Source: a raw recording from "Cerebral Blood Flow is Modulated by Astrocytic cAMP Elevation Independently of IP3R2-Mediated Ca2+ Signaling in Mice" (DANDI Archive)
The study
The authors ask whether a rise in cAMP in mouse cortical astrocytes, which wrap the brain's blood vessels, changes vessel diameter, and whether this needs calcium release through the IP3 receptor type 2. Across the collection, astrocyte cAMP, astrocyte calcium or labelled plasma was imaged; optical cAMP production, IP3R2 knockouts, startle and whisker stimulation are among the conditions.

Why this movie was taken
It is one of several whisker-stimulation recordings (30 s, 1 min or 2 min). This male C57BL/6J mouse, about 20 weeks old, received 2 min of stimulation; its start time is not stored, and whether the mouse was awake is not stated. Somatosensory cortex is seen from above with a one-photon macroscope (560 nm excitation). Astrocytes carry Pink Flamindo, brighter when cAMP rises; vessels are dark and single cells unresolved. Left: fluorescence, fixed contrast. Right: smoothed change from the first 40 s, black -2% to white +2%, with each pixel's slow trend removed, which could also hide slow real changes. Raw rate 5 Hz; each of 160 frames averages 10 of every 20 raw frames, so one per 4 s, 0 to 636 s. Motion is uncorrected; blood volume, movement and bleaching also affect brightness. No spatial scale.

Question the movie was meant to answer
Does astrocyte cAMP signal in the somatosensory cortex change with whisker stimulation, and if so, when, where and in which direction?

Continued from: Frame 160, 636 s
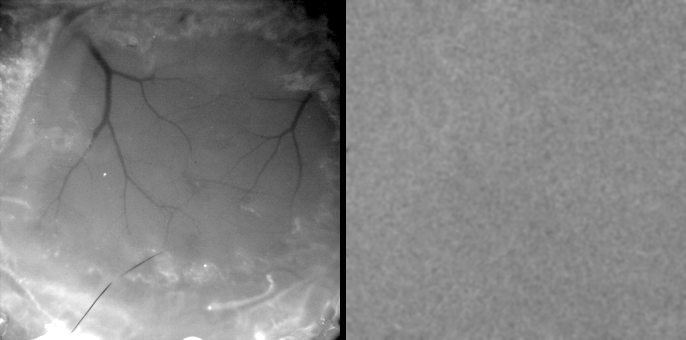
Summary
Astrocytes tile this cortex and wrap its vessels, and Pink Flamindo in them should brighten if noradrenaline or another Gs-coupled signal makes cAMP. Whisker input should also send more blood to barrel cortex, and haemoglobin absorbs the light that reports cAMP. The cortex was flat at 0 s and dipped slightly at 40 s. At 68 s the left pial tree brightened, the right more weakly, and a diffuse patch below the left tree's fork became 0.15 to 0.2% darker than its surroundings. A broad rise peaked at about 0.65% at 80 s and had roughly halved by 92 s. The patch held until 184 s and was gone by 196 s, about 120 s after it began. As it cleared, the left tree darkened, most at 196 s, and recovered by 216 s. Afterwards the tissue only fluctuated by up to about 0.4%, often in single 4 s steps shared with the margins (244, 272, 352, 432, 484 s), and slower lifts around 440 to 480 and 532 s did not last. Neither tree visibly changed calibre.

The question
The movie answers only partly. Whisker stimulation probably ran from just before 68 s to about 186 s: the patch lasts 2 min, and in this mouse's 30 s recording it appears in the same place at 68 s and clears by about 104 s. The response seen is mainly vascular. I saw no local astrocyte cAMP increase. The best candidate for a cAMP rise is the broad increase at 68 to 88 s, which was larger than any later swing and has counterparts in most other recordings, but it was short and equally strong in the margins. The patch is the only local decrease. Its abrupt start and end with the vascular response fit extra blood better than lower cAMP. Haemoglobin absorption and detrending mean that a small, slow or masked cAMP response, in either direction, cannot be excluded.

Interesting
1. The left tree brightened at 68 s, faded to near baseline by about 120 s although the patch persisted, and darkened at 188 to 212 s. If it is a vein, oxygenated blood arrives at stimulus onset, and blood draining the patch is briefly less oxygenated after the end. Confidence in the link to the stimulus is fairly high, because the dark phase comes earlier after shorter stimuli in other recordings; confidence that it is a vein is moderate. Flow direction and two-wavelength haemoglobin imaging would test it.

2. The patch held a nearly constant contrast for 2 min while the wider signal rose and fell. It is probably activated whisker territory holding extra blood; astrocytes making less cAMP could add to it. Confidence in the territory is fairly high, in the cause moderate. A fainter darkening there late in the recording grew slowly and could come from trend removal. Mapping the barrels and repeating with a cAMP-insensitive Pink Flamindo mutant, with haemoglobin correction, would separate the causes.

3. The broad rise at stimulus onset could be an arousal-linked cAMP pulse or a shared optical change. In mice, 10 s air puffs raised no detectable astrocyte cAMP, whereas 30 s of noradrenergic axon stimulation did (PMC6981284), so a rise that halves in about 10 s is a weak candidate. Confidence that it is cAMP is low. Blocking β-adrenergic receptors, and recording a fluorescent target outside the brain at the same time, would test it.

